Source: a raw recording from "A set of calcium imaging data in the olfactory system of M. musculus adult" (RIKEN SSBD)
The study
In vivo two-photon GCaMP imaging of the adult mouse olfactory system (sensory neuron cell bodies, their axon terminals in glomeruli, and mitral/tufted cells), comparing activity during nasal airflow and during odors at several dilutions.

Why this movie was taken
It is one trial of many, not chosen for what it shows. A tracheotomized mouse receives butyric acid 1:100 (inferred from the file label) for 12 s under artificial sniffing, one cycle per 0.6 s (inferred). GCaMP3 (brighter when calcium rises) is in mitral/tufted cells, probably dendrites in glomeruli (inferred). Both panels show the same 199 x 24 µm strip. Top, gray: fluorescence. Bottom: dF/F against the mean of 48-53 s, blurred by 4 µm; black no change, red +30%, yellow +80%, white +150% or more, blue -25%, cyan -50%. 270 frames, 0.104 s apart, each the mean of 3 scans, cover 48.0-75.9 s of an 81 s recording. Odor times are not recorded; onset near 55 s is inferred from other trials, so offset would be near 67 s. No motion or bleaching correction; detector offset not subtracted.

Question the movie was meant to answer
Does mitral/tufted cell fluorescence change around the odor period, and if so where, in which direction, when, and with any sniff-cycle rhythm?

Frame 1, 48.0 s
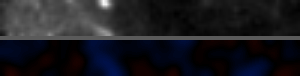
Mitral and tufted cells, the output neurons of the olfactory bulb, are probably being filmed here through their GCaMP3-filled dendrites. Each such cell typically sends one apical dendrite into one glomerulus, where its tuft receives glutamate from sensory axons that share a single odorant receptor. Known work shows that local interneurons also inhibit these tufts, so an odor can raise or lower their calcium, and that sensory neurons can respond to airflow itself, so sniffing alone can pace the circuit [PMC7378796]. The trial asks how butyric acid shifts dendritic calcium on top of that airflow drive.

The strip's brighter, finely textured third spans roughly 75 µm, about the width of a mouse glomerulus, and is probably packed with labelled dendritic tufts. At its border lie a compact bright body some 7 µm across, perhaps a thick dendrite or a small soma, and an oblique process that may be a dendrite. The remaining tissue is dim and may hold few labelled dendrites in focus.

Calcium is near its pre-odor average: the signal deviates by only a few percent, in patches of both signs that ignore these structures. That average spans many sniffs, so matching it does not mean that the cells are silent. One frame cannot reveal a sniff rhythm.

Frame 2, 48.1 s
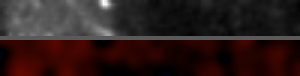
The tufts may be receiving a small airflow-driven input, since odor is not expected for about another 7 s. Within 0.1 s the mixed patches of the first frame give way to a weak rise over most of the strip, about 8% above baseline in the presumed glomerulus and about half that in the dim tissue. A sniff could do this: sensory axons firing together would depolarize many tufts at once, and GCaMP3 can begin to brighten within about 100 ms.

The dim tissue rises too, however, so out-of-focus fluorescence, slight axial movement or a brightness fluctuation could explain part of it. The compact bright body stays near baseline, which argues mildly against a uniform change in illumination. The rise remains close to frame-to-frame flicker; if sniffing paces it, it should return about every six frames.

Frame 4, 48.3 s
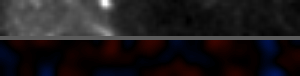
The presumed glomerular tufts return to their average calcium level, and the speed of that return does not rule out a calcium signal. The weak increase persists to 48.2 s, averaging about 9% and reaching 15% in part of the glomerulus, then gives way by 48.3 s to faint patches of both signs across tufts and dim tissue alike. Purified GCaMP3 releases calcium with a half-time near 0.13 s at body temperature [PMC4630588], so a small transient can shrink markedly within one or two frames. The baseline is an average over 5 s and not a silent level, so calcium may simply be falling from a sniff peak toward the trough of an ongoing cycle.

Airflow input therefore remains possible, and the tufts' rise was about twice that of the dim tissue. Slight axial brain movement from heartbeat or from the animal's own breathing through the trachea, or a brightness fluctuation, could produce a similar change. A similar rise near 48.7-48.8 s, again strongest in the tufts, would favour sniffing.

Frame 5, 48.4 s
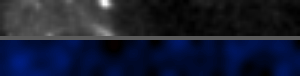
The tufts may be in the pause between two sniff-driven inputs, as their calcium signal now falls about 7% below its average within 0.1 s. The deepest patches, about 12%, lie in the presumed glomerulus; dim tissue falls about 5%. No active inhibition is needed for such a dip, because the average includes the sniff peaks and calcium should fall below it between them.

The compact bright body again stays near baseline, as it did when the rise began. That would fit movement, which would alter a thick structure less than fine dendrites and out-of-focus fluorescence, but also a structure with little sniff-driven calcium.

The dip comes about 0.3 s after the rise, half a sniff cycle, so a rhythm at sniff frequency is possible, though heartbeat or breathing could produce the same swing. A repeat near 48.7-48.8 s that is stronger in the tufts than in dim tissue would support neural activity.

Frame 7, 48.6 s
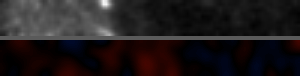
The tufts are back near their average level, probably on the rising side of a sniff cycle, with no sign of a lasting change in activity. The glomerulus stays about 7% and the dim tissue about 5% below baseline through 48.5 s, then they recover together by 48.6 s to weak patches of both signs. GCaMP3 can brighten this fast, so the speed does not exclude calcium entry. The clearest positive patch lies in dim tissue just outside the presumed glomerulus, where few labelled dendrites are evident. Out-of-focus dendrites there may share the rhythm, or slight movement may add to it.

A rise, a dip of about 0.2 s and a recovery would fit a cycle near 0.6 s, but less than one full cycle has been seen. Breathing through the trachea could move the tissue at a similar rate. Heartbeat is less likely: a mouse heart typically beats several times per second, so it would need aliasing by the frame rate to look this slow.

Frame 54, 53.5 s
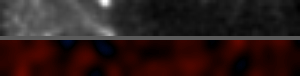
The tufts keep the same average calcium for almost 5 s while it rises and falls with what is probably each sniff. The cycle lasts 0.60 s and has now repeated about nine times, matching the inferred sniff rate. Around this frame the tufts sit about 6% above baseline at 53.0 s, fall to about 10% below it at 53.3 s and are about 6% above again by 53.5 s. Airflow alone is known to pace sensory axons and mitral and tufted cells in odor-free air [PMC7378796], so this is probably the mechanical drive of air on the sensory neurons relayed to the tufts.

The swing is nearly twice as large in the tufts as in the nearby dim tissue, and the compact bright body moves sideways less than 0.1 µm in step with it. Both points favour calcium over tissue movement. Dim tissue swings at the same time, however, perhaps through out-of-focus dendrites, so a small axial movement or brightness change is not excluded. The unsubtracted detector offset may also mute the dim tissue's fractional change. No odor response is visible yet.

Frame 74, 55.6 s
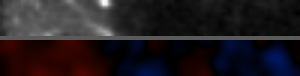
The presumed glomerular tufts may be starting to take up calcium beyond their ordinary sniff cycle, because their signal separates from that of the dim tissue for the first time. Both fall about 6-8% below baseline at 55.1 s and recover by 55.3 s, with the tufts rising further and peaking at about 11% on average at 55.4 s. The dim tissue then slips back to or below baseline, while almost the whole glomerulus stays about 5% above it at 55.6 s. About one cycle earlier, near 55.0 s, both were low.

Opposite signs are hard to explain by a shared brightness change, and detector offset could mute the dim tissue's dip but not reverse it. The tufts normally reach their trough together with the dim tissue, so an extra input seems to be arriving early in this cycle. Butyric acid may be adding sensory glutamate to the airflow drive, since onset is inferred near 55 s. The excess is still within the size of earlier swings, and axial movement could affect the tufts differently; it must survive the next trough to count as a response.

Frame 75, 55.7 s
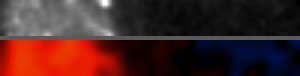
The presumed glomerular tufts now show a clear calcium response, probably the first strong sensory volley evoked by butyric acid. Within 0.1 s their GCaMP3 signal climbs from about 5% to roughly 30-40% above baseline, beyond every earlier swing, while most of the dim tissue stays near or slightly below baseline. The shared rhythm should be near its trough now, so the tufts have passed the test I set, and slight movement is no longer a good explanation.

Nearly the whole glomerulus rises together. That fits tufts sharing input from one receptor type, and known gap junctions and glutamate spillover between tufts could help synchronize them. Such a steep rise probably reflects a burst of firing, with calcium entering through voltage-gated channels and NMDA receptors. The foot of the oblique process rises about 20%, so it probably belongs to, or lies among, responding dendrites. The compact bright body gains only about 10%; it may belong to a less responsive cell, or it may be saturating the detector. Whether the response follows each sniff needs further cycles.

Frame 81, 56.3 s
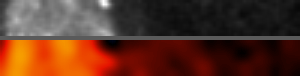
The tufts are probably being driven by successive sniffs of butyric acid, each adding a calcium pulse before the last has cleared. The first pulse peaks at 55.9 s, about 60% above baseline on average and 75% in the strongest zones, and sinks to about 30% by 56.2 s. A second then lifts the glomerulus to roughly 50% at 56.3 s, about 0.6 s after the first steep climb. The high trough fits GCaMP3's unbinding time or continued firing between sniffs.

Dim tissue peaks later, near 56.0 s at 15-22%, and is still falling as the tufts climb again, so the second pulse is not simply a shared swing. The dim tissue's peak is well above its pre-odor swing of about 5% and may come from weakly active, out-of-focus dendrites, with some scattered glomerular light added.

Two zones of the glomerulus brighten most in both pulses, perhaps where more responsive tufts lie. The compact bright body gains only about 10%. Two pulses suggest sniff pacing but do not establish it.

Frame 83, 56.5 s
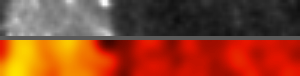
The presumed glomerular tufts bring their second calcium pulse to a peak, again probably after a sniff-timed volley of glutamate from sensory axons. Their signal climbs from about 50% to 60% above baseline on average by 56.4 s, with 75-80% in the strongest zones, and then levels off. It peaks no higher than the first pulse despite starting from a raised trough, so calcium is not visibly building up; a smaller second influx, from adaptation or local inhibition, could explain that. The same two zones brighten most again, which supports a stable difference among tufts.

The dim tissue follows late: it reaches only about 15% at 56.4 s, then jumps to about 25% while the tufts hold steady. Tissue bordering the glomerulus gains least, though it is brighter at rest, so the scattered glomerular light I suggested is a poor explanation. Before the odor the dim tissue swung by only about 5% and in step with the tufts; now it swings several times further and about one frame behind them. Weakly labelled or out-of-focus dendrites, perhaps of other glomeruli, are therefore probably responding to the odor with a delay. The dim tissue's low brightness leaves its size uncertain.

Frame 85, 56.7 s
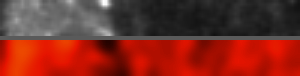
The presumed glomerular tufts are clearing their second calcium pulse, probably in the pause before the next sniff. Their signal falls from about 60% above baseline on average to about 50% at 56.6 s and 32% now, near the first trough, so calcium again shows no build-up between cycles. The same two zones stay highest. Nearly halving within 0.2 s is within GCaMP3's reach, since the purified indicator unbinds calcium with a half-time near 0.13 s at body temperature [PMC4630588]. Less influx between volleys, perhaps helped by local inhibition, is enough to explain the fall.

The dim tissue does not follow: it climbs to 30-35% at 56.6 s while the tufts are already falling, then slips to about 25%. A shared swing therefore cannot account for the start of the tufts' decline.

Dim tissue peaks after the tufts for a second time, and higher than before. That favours a delayed odor response in weakly labelled or out-of-focus dendrites, but its low brightness makes small background changes look large.

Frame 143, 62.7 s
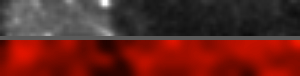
The presumed glomerular tufts still answer sniffs about 7 s into the response, but now clear more calcium between pulses, probably through sensory adaptation or local inhibition. Their signal climbs from about 13% above baseline at 62.2 s to about 45% at 62.4-62.5 s, with 60% in the strongest zones, then falls to about 18% now. Early peaks averaged about 60% and early troughs 23-31%. Each pulse still adds a little over 30%, close to the second pulse of the train, so mainly the level beneath the pulses has sunk. Mitral cells are known to adapt to continuous odor [PMC5719977]. The same two zones brighten most.

Pulses have followed one another every 0.60 s throughout, which strengthens the case for sniff pacing. They also peak about 0.1 s earlier in the cycle than the pre-odor swing did, so the odor seems to advance the tufts' timing as well as enlarge their pulses.

Dim tissue is lowest as the tufts climb and peaks near 25% at 62.6 s, about 0.1 s behind them. Before the odor it swung in step with the tufts and about half as far, and its troughs now stay about 5-10% above baseline. A weak, delayed odor response in other dendrites fits that better than movement or slow drift.

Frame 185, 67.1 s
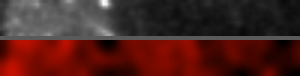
The presumed glomerular tufts still fire a calcium pulse with each sniff about 11 s into the response, and the response has settled to a steady size. Their signal rises from about 14% above baseline at 66.5 s to 34% at 66.6 s, peaks at about 43% at 66.7 s, with 55% in the strongest zones, and is down to about 11% by 67.0 s. Peaks of 42-48% and troughs of 9-14% have recurred every 0.60 s since 62 s, so most of the decline came earlier. Adaptation of the sensory neurons could explain that decline, as could GABA from local interneurons reducing glutamate release from their axons; neither is visible here. Bleaching fits poorly, because the level has hardly moved for several seconds.

The unbroken train further supports sniff pacing, and the same two zones brighten most. Dim tissue again peaks about 0.1 s later, at 66.8-66.9 s and 23-29%, and so remains raised as well. Odor offset is not yet evident: the small rise to about 18% at 67.1 s comes when the next volley is nearly due and is probably its start.

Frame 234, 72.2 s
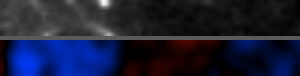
The presumed glomerular tufts have swung from excitation to sustained suppression, probably because butyric acid has ended. Their last pulse peaks at 67.3 s as high as those before it, the one due near 67.9 s is missing, and calcium falls through its pre-odor average near 67.75 s to about 15% below by 68.2 s. Odor delivery to the nose therefore probably ended around 67.3-67.8 s. Dim tissue peaks once more, at about 20% near 68.0 s, when the tufts are already below baseline, so its late response is not light scattered from them.

The tufts now sit about 16-20% below baseline, and even their pre-odor sniff swing is almost gone, about 1% where it was 8%. Nearby dim tissue still swings by about 5%, as it did before the odor. Neither shared movement nor a brightness change would spare the dim tissue, so the lost swing was probably airflow-driven calcium, and the tufts were partly active before the odor.

Adapted sensory neurons could now release less glutamate, or local inhibition could outlast the odor. In rats, blocking the olfactory nerve barely lowers spontaneous firing in the bulb [PMC3166066], which leans toward inhibition.

Thin processes, probably dendrites, stand out as the surrounding tufts dim. The compact body falls less, which argues against uniform bleaching. Slow axial drift remains possible; recovery of the tufts would favour suppression.

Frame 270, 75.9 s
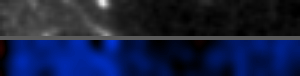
The presumed glomerular tufts stay below their pre-odor calcium level to the end of the recording, but they have begun to recover and are probably following sniffs again. Over the last sniff cycle their GCaMP3 signal moves from about 17% below baseline at 75.5 s to 9% below at 75.7 s, then sinks to about 14% below. This swing had almost disappeared at 69-72 s, about 1%, and has grown back to 3-4% since 73 s, while the average rose from about 18% to 14% below baseline. Dim tissue kept its swing throughout, so the regrowth in the tufts is better explained by returning airflow drive than by movement.

The return of both level and rhythm supports temporary suppression after the odor, from adapted sensory neurons or lingering inhibition, over bleaching, which would not reverse. Dim tissue farthest from the glomerulus stays about 10% below baseline, so slow axial drift may still contribute, and a longer recording would show whether the tufts recover fully. The sniff-paced excitation during odor stands, because its pulses were far larger in the tufts and came earlier in the sniff cycle than the swing they share with the dim tissue outside odor.

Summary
Mitral and tufted cells receive glutamate from olfactory sensory axons on dendritic tufts inside glomeruli, while local interneurons inhibit both partners. Here the presumed tufts probably belong mostly to one glomerulus. From 48 s to about 55.5 s their calcium kept a steady average but swung by about 8% either side of it every 0.60 s. This was probably airflow drive, because the swing nearly vanished from the tufts after the odor while dim tissue kept swinging.

At 55.6-55.7 s the tufts began a strong response, probably to butyric acid. Twenty pulses, 0.60 s apart, peaked from 55.9 to 67.3 s. The first averaged about 60% above baseline, with 75-80% in the strongest zones. Peaks settled at 42-48% and troughs fell from about 30% to 9-14% by 62 s, consistent with adaptation or inhibition; both then stayed nearly constant. The train's roughly 12 s length matches the inferred odor period. Calcium then fell to 15-20% below baseline with almost no sniff swing, and from about 73 s both level and swing began to recover.

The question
The movie answers this clearly for size, place and timing, less so for cause. Fluorescence rises across nearly the whole presumed glomerulus from 55.7 s. Dim tissue also rises, by about 20% on average, with peaks about 0.1 s after the tufts'; it stays raised for about a second after the tufts have fallen, so this is not scattered tuft light. Fluorescence in the tufts drops below baseline from about 67.8 s. A 0.60 s rhythm is present before, during and, weakly in the tufts, late after the odor. It matches the inferred sniff rate, and the same course repeats in three other butyric acid trials, but no airflow trace proves phase locking. Slow axial drift may add to the late decrease; bleaching is unlikely, because the signal recovers. Unrecorded odor times and the lack of a blank trial leave odor causation inferred.

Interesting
1. The odor seems to change the tufts' timing as well as their calcium. Their pulses peak about 0.1 s earlier in the cycle during odor than the airflow swing before it, while dim tissue hardly shifts. The same advance appears in all four trials, so it is fairly certain; stronger sensory drive reaching threshold sooner is a guess. Recording airflow and testing several dilutions would show whether the advance grows with concentration.

2. After the odor the tufts lose their sniff swing along with their average calcium, then regain both together. Reduced glutamate release from adapted sensory axons or lingering local inhibition could do this. The loss is well supported, its mechanism unknown. Imaging sensory terminals and tufts together, with and without GABA-B blockade, could separate the two, and a calcium-insensitive red label would exclude drift.

3. Two glomerular zones repeatedly brightened most in the pulses, perhaps because they contain more responsive tufts or different proportions of mitral and tufted dendrites. Their repetition is fairly convincing; their cellular basis is a guess. Sparse labelling that traces tufts to their somata, repeated across odor concentrations, would show whether distinct cells explain them.

